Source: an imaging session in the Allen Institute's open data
# Inhibitory neurons of visual cortex change their response when a mouse rests, not when it quits

Halfway through an hour of training, this mouse largely gave up on its task. It kept running on and off for ten more minutes, and then it sat still. Losing interest and ceasing to move often arrive together, but here they came apart, while 534 inhibitory neurons in primary visual cortex were being recorded and the same pictures kept flashing.

The cells' response to the pictures was untouched by the first event and transformed by the second. In the running mouse, working or not, each flash drew one sustained pulse of activity from the population. In the resting mouse the pulse broke into three small beats, the last arriving when nothing was happening on the screen. A drop of water could restore the pulse for a few seconds without any running. Through all of this the cells went on signalling which picture was being shown.

## The cells and the task

Inhibitory neurons release GABA and set how strongly, and for how long, the cortex answers its input. Other work divides them into families. Parvalbumin cells inhibit the bodies of excitatory neurons, and somatostatin cells inhibit their dendrites. VIP cells mainly inhibit other inhibitory cells, and neurogliaform cells, common near the surface, spread slow inhibition. In this four-month-old male the calcium indicator jGCaMP8s was targeted to all the families together, so any family named below is an inference.

The cells lay in a column 400 µm wide, sampled about 11 times a second at eight depths from 30 to 294 µm, roughly layers 1 to 3. Activity is given as a percentage of baseline fluorescence (ΔF/F).

The mouse was at the training stage in which natural pictures replace gratings. One of eight pictures appeared for a quarter of a second, every three quarters of a second, and repeated until another took its place. Licking after a change earned water, and licking too early postponed the change. For 30 minutes the mouse worked, reporting 87 of 111 changes while licking at only 12% of repeats. Having received about 0.9 ml, it largely quit. In the next ten minutes it reported 10 of 53 changes but still ran 57% of the time. In the last twenty minutes it reported 1 of 108 and ran 3% of the time.

## The flash response survives quitting and collapses at rest

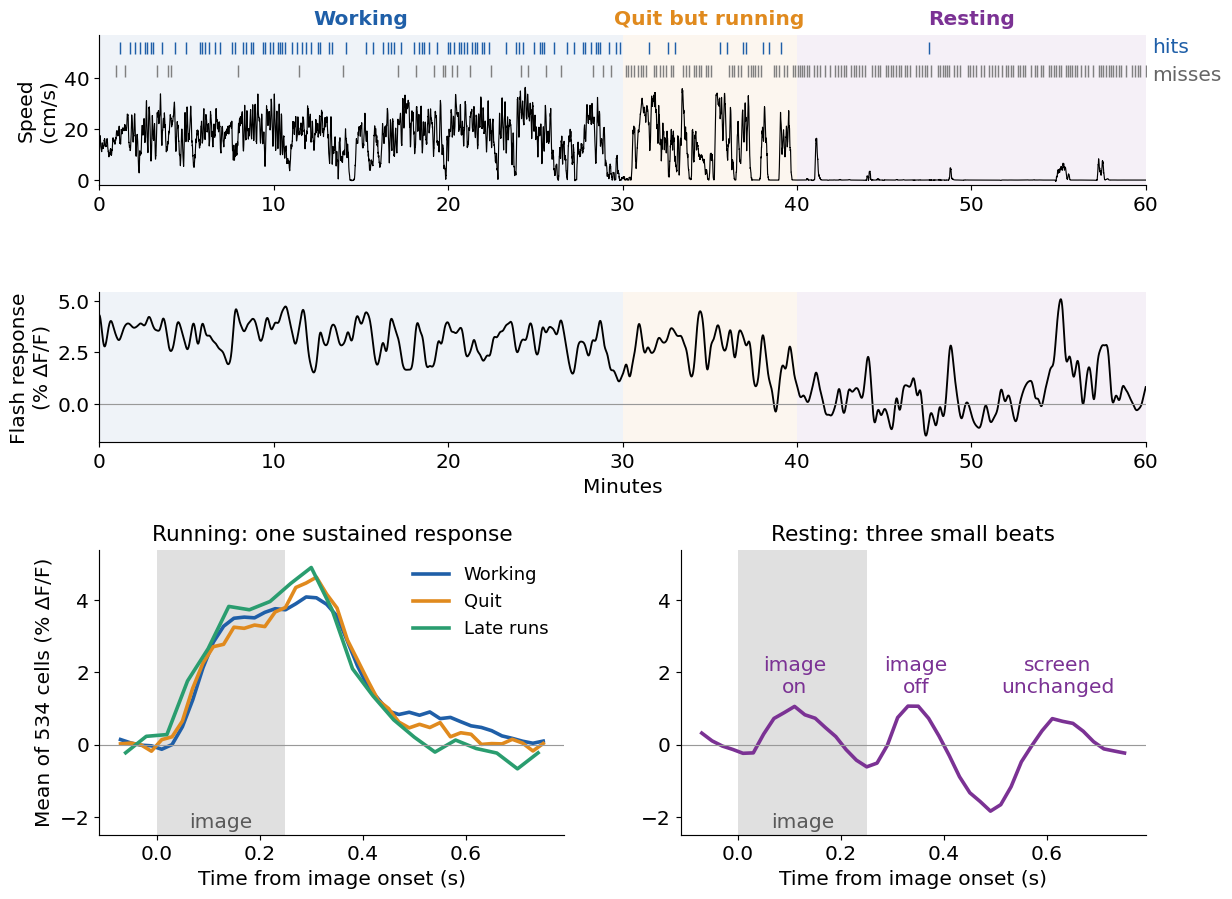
*Top: behaviour and the population's response to repeated pictures across the hour. Bottom: the average flash cycle during running and rest.*

While the mouse worked and ran, the population began to rise about 50 ms after a picture appeared and stayed up until just after it vanished. The flash response, meaning the rise from just before onset to 0.1 to 0.35 seconds after it, averaged 3.3%. In the mouse that had quit but was running, it was again 3.3%. Largely the same cells carried it, with a rank correlation of 0.85 between the two periods. At rest the response averaged 0.2%, indistinguishable from zero, although a small, brief onset response remained.

Fatigue of the cells or fading of the indicator cannot explain this. The response was already down to 0.4% during pauses in minutes 30 to 40, and it returned to 3.5% during five short runs in the last twenty minutes. Speed mattered little: 2.9% at a walk of 2 to 10 cm/s and 3.4% above 27 cm/s. The circuit behaved more like a switch than a speedometer.

The focus probably drifted, since 28% of cells changed appreciably in brightness, but the remaining cells showed the same collapse. Glow from the surrounding inhibitory axons and dendrites, the neuropil, may inflate the response. Discounting that glow completely halves it, to 1.6% in running against −0.1% at rest.

Running is known to increase the activity of VIP, somatostatin and parvalbumin cells alike during visual stimulation (Pakan and colleagues, 2016). The likely mechanism here is that an aroused thalamus and cortex keep excitatory cells firing throughout the picture, and inhibitory cells, which pool that excitation, follow. Working at the task added nothing measurable to the response to repeats.

## Resting cells beat three times per picture

At rest the population peaked about 0.11, 0.34 and 0.62 seconds after each picture appeared. The first two peaks fit the picture's onset and offset. The third rose out of a deep trough, more than a third of a second after the screen had last changed. Together they make a ripple of four cycles a second. Compared with the working period, this component grew 2.6-fold, while the once-per-flash component shrank to 28% of its former size.

The third beat was reliable in 358 cells, two thirds of the population, and in 242 with the neuropil fully discounted. The ripple appeared at superficial, middle and deep levels, with most cells close to the same phase. It took time to develop: the third beat was absent in the first three seconds after a run, half grown between 3 and 12 seconds, and full size thereafter. Its size also varied nearly threefold among the eight pictures. Light leaking from the screen could not produce a beat during constant grey, and body movement is an unlikely source of one that appears only in stillness.

Mouse visual cortex is known to produce an alpha-like rhythm at 3 to 5 cycles a second, which visual stimuli can trigger (Einstein and colleagues, 2017) and which has been tied to the loop between thalamus and cortex (Nestvogel and McCormick, 2022). The ripple may be that rhythm, seen through the inhibitory cells. The task may be unusually good at exciting it, because picture onset and offset are one cycle apart and successive pictures three cycles apart.

The evidence stops short of a self-sustaining oscillator. Fluctuations not locked to the pictures doubled in this frequency band at rest, but slower ones grew about as much. A single rebound after the offset response would also explain the third beat.

## Running lifts every depth, and rest separates the layers

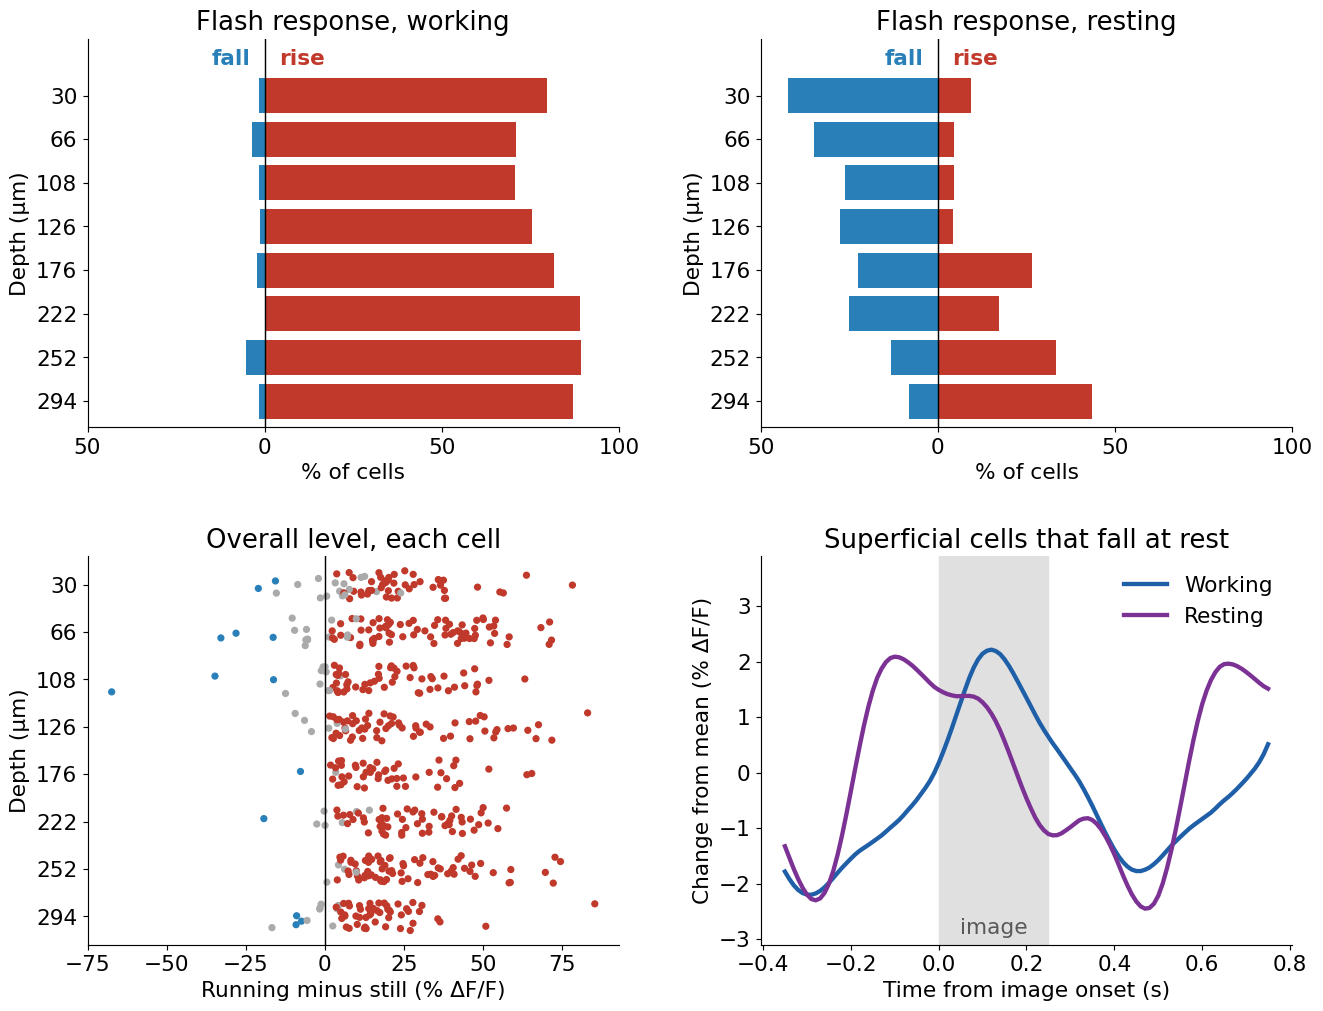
*Top: the share of cells that reliably rise or fall after a flash. Bottom left: the effect of running on each cell's overall activity; grey cells show no reliable effect. Bottom right: the superficial cells that fall at rest, followed through the flash cycle in both states.*

Apart from shaping the flash response, running raised the overall activity of 472 cells (88%) and lowered it in just 17 (3%). From minute 26 onward, when running and stillness alternated, the median cell gained 19% ΔF/F, about six times the average flash response, and a tenth of the cells gained more than 50%. The median gain was similar at all depths. It was about 15% earlier in the hour, and 14% with the neuropil fully discounted. Ten randomly chosen cells were enough to tell running from stillness with 91% accuracy. Cells that gained most from running tended to have weaker flash responses (rank correlation −0.26).

The flash response did depend on depth. During work it averaged 4.9% in the three deepest planes, against 2.1 to 2.4% above them. Even so, most cells at every depth rose after a flash: 79% in all, while 2% fell. With the neuropil fully discounted, those shares become 51% and 10%, and only about a third of the most superficial cells still rise.

At rest the layers parted. In the top two planes, nominally layer 1, only 7% of cells now rose after a flash and 38% fell. In the three deepest planes the balance was the reverse, with 31% rising and 15% falling. A small group of 33 cells kept a strong response at rest, averaging 5.8%, and 27 of them lay below 200 µm.

The superficial fall was mostly a change of timing. The cells that fell swung by about 4.5% ΔF/F in each cycle, whether the mouse worked or rested. During work they ramped up through the grey gap, peaked 0.12 seconds after onset and declined while the picture was still showing. At rest they had a large third beat and peaked 0.1 seconds before onset, so the picture found them already on the way down. Measured against the last 0.3 seconds of grey, which include the trough before that beat, only 8% of superficial cells fell.

Inhibitory subtypes are known to depend differently on state: VIP and neurogliaform-related cells are most active in running, while some parvalbumin cells favour quiet, oscillating states (Bugeon and colleagues, 2022). A plausible guess is that the deep survivors are parvalbumin cells with strong feedforward input, whereas the superficial cells are VIP or neurogliaform cells that recover between pictures, gradually in running and in one rebound at rest.

## Water quiets the cells of a running mouse and rouses those of a resting one

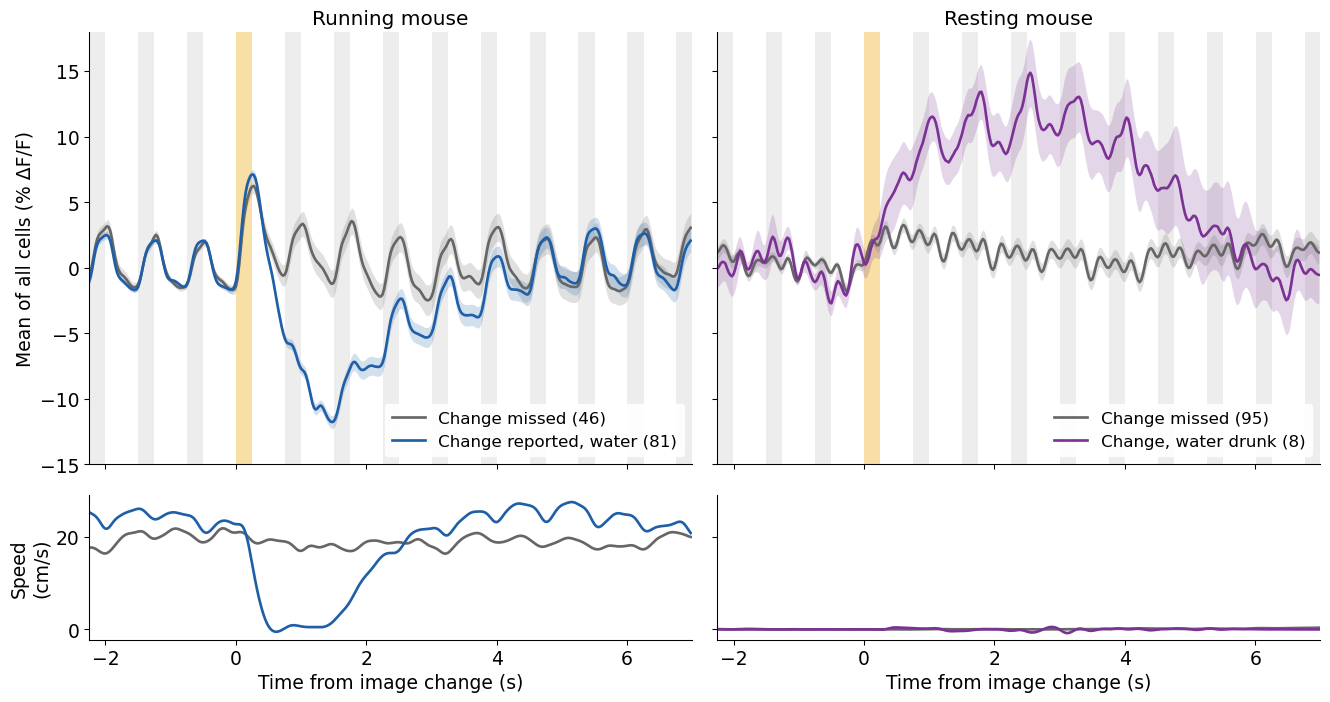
*Population activity, relative to its earlier level, and speed around a picture change (gold). Grey bars mark repeats, and brackets give the number of events.*

When the running mouse earned water, it stopped to drink, and the inhibitory population fell from 16% to 7% ΔF/F in about a second. The dip occurred on 87 of 88 such stops. It involved 466 cells, and only 11 rose.

Much of this dip belongs to stopping. It was deeper when the mouse lost more speed (correlation about 0.5). Stops for unrewarded licks gave a smaller dip of about 2% ΔF/F, but those stops were usually shorter, and the few in which the mouse stayed stopped gave 6 to 7%. Stops without licking produced a slower decline, so drinking may hasten the fall.

Late in the session the apparatus offered occasional free drops. On eight occasions, seven free and one earned, the resting mouse drank without running. Now the population rose by 9% ΔF/F, and the cells that had fallen most during the earlier drinks tended to rise most. The flash response also came back, from −0.1% beforehand to 2.8%, increasing on all eight occasions, and the third beat disappeared. After about five seconds the response was gone again. Picture changes without water had no such lasting effect.

Eight events are few, but they indicate that the sustained response does not need locomotion. Arousal is the probable common cause, perhaps delivered by acetylcholine or noradrenaline. The pupil was not available to confirm this, and mouth movements remain an alternative. Reward is known to activate most VIP cells across the cortex (Szadai and colleagues, 2022). Such a signal could contribute to the rise at rest, but in the running mouse it would have been outweighed by the stop.

## A new picture doubles the response, even when the mouse ignores it

In the quarter second before most licks began, a reported change drew a response of 7.4%, against 3.4% for repeats of the same pictures. The increase was reliable in 286 cells (54%), and only four cells responded less. Superficial cells were the most sensitive in proportion, nearly tripling their response, while deep cells roughly doubled theirs. Eighty random cells distinguished a change from a repeat with 84% accuracy, and all the cells together reached 91%.

The signal did not require a report. Changes that the running mouse missed, half of them after it had quit, still drew 6.5%, only modestly less than reported ones (p = 0.03). At rest, when the mouse ignored almost everything, changes drew 1.7% more than repeats, about half the extra response seen in running. Conversely, repeats that provoked a mistaken lick drew no extra response.

The extra response lasted for one flash and was gone by the second showing. Fast adaptation of picture-specific excitatory inputs would produce this: a new picture recruits rested synapses, and the inhibitory cells sum them. Since the cells registered many changes that the mouse let pass, those failures may have arisen beyond this circuit.

## The cells still identify the picture at rest

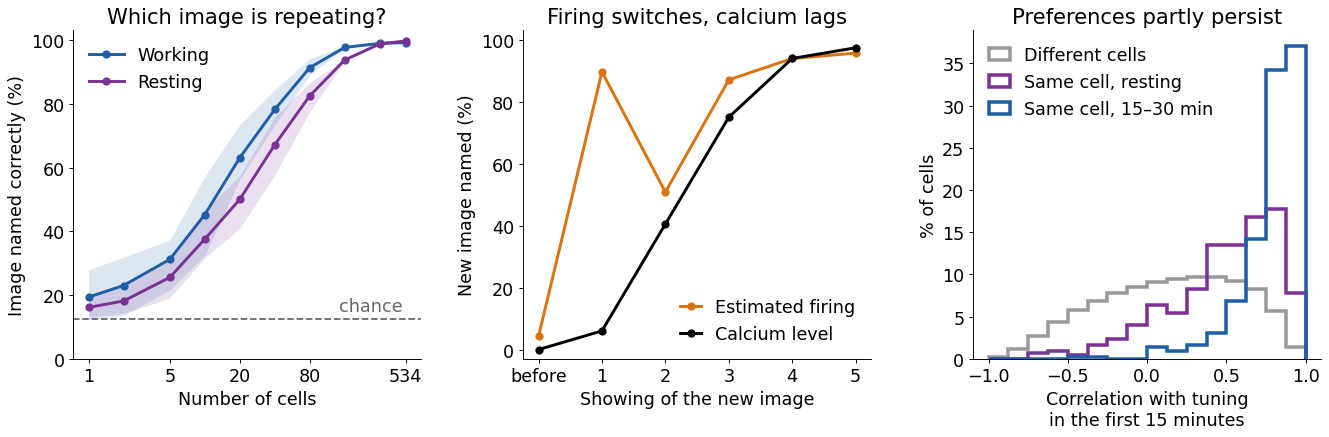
*Left: how well random groups of cells identify the picture. Middle: how soon the population names the new picture after a change during work; the dip at the second showing comes from stops to drink. Right: how well each cell's picture preferences persist.*

The loss of the average response did not mean a loss of vision. Each picture set its own pattern of higher and lower activity across the cells. During work, 20 random cells identified the repeating picture on 60% of unseen flashes, 80 cells on 91%, and all cells on 99%, where chance is 12.5%. Twenty of the most selective cells reached 85%.

At rest the whole population did equally well, though smaller groups needed nearly twice as many cells to match a given accuracy. The patterns from the working period identified 84% of resting flashes, so the code was largely shared between states. The eyes were therefore not simply shut, although drooping lids cannot be excluded.

The calcium patterns outlasted the pictures, identifying them with 97% accuracy even during the grey gaps. After a change, the pattern moved only 34% of the way to the new picture on the first flash, 60% on the second and 73% on the third. On more than nine first flashes in ten it still pointed to the old picture.

This looks like a short memory of the kind the task needs, but lingering calcium is enough to explain the lag. The cells' firing, estimated by removing the slow decay of calcium, named the new picture on 90% of first flashes during work and 83% at rest. The neuropil, whose thin processes should clear calcium faster, also switched sooner. Slow build-up flatters the accuracies above. Estimated firing during a single flash identified a repeating picture 94% of the time during work and 78% at rest, and the bare step in fluorescence gave 67% and 33%. Each resting flash did therefore add less readable information.

## Preferences are broad, fairly stable and lopsided

In the first quarter hour, 437 cells (82%) distinguished among the pictures. Their tuning was broad: in the next quarter hour, a typical cell's ΔF/F was 1.9 times as high for its favourite as for the others. Its profile across the eight pictures correlated at 0.85 between those periods, against 0.19 for pairs of different cells. The correlation with the first quarter hour fell to 0.69 after the mouse quit and 0.51 at rest. The same picture remained the favourite in 60%, 48% and 35% of cells in the three later periods, against about 20% by chance. Both time and state seem to contribute, and noisier resting responses probably do too.

One picture was the favourite of a quarter of the cells in the first quarter hour and nearly half in the second, although cells that fluctuate together can crowd onto one favourite by chance. Its effect on the overall level was firmer. Across the working period it held the population at 22% ΔF/F, against 11 to 19% for the others, and it kept that lead at matched running speeds and at rest. Yet it drew one of the two smallest flash responses, half that of the strongest picture. A picture's power to sustain inhibitory activity was thus separate from its power to pulse it.

The cells that favoured this picture were most common between 66 and 176 µm deep. They gained about twice as much from running as other cells and responded less to flashes (2.4% against 4.0%). VIP cells are known to prefer weak, low-contrast stimuli and to be suppressed by strong ones (Millman and colleagues, 2020). One guess is that this picture offered little contrast to this patch of cortex and so released VIP cells from inhibition. The pictures were not available to check.

## What this hour suggests

In this one mouse, the inhibitory population carried three kinds of signal: a large shared level set by behavioural state, a pattern across cells set by the picture, and a pulse or ripple whose shape depended on state. The recording does not show the resulting inhibition of excitatory cells.

Learning may change the mixture. In extensively trained mice, VIP cells ramp up between familiar pictures and are suppressed when one appears, while novel pictures excite them (Garrett and colleagues, 2020). In this working mouse most cells rose after a flash, yet about a quarter of the superficial cells already ramped through the grey gap, so one session cannot say how familiar the pictures had become. It does show how easily such a comparison could mislead. Within one hour, with the same cells and pictures, the share of superficial cells that fell after a flash went from 3% to 38% as the mouse came to rest, largely because their peak moved a fifth of a second earlier.

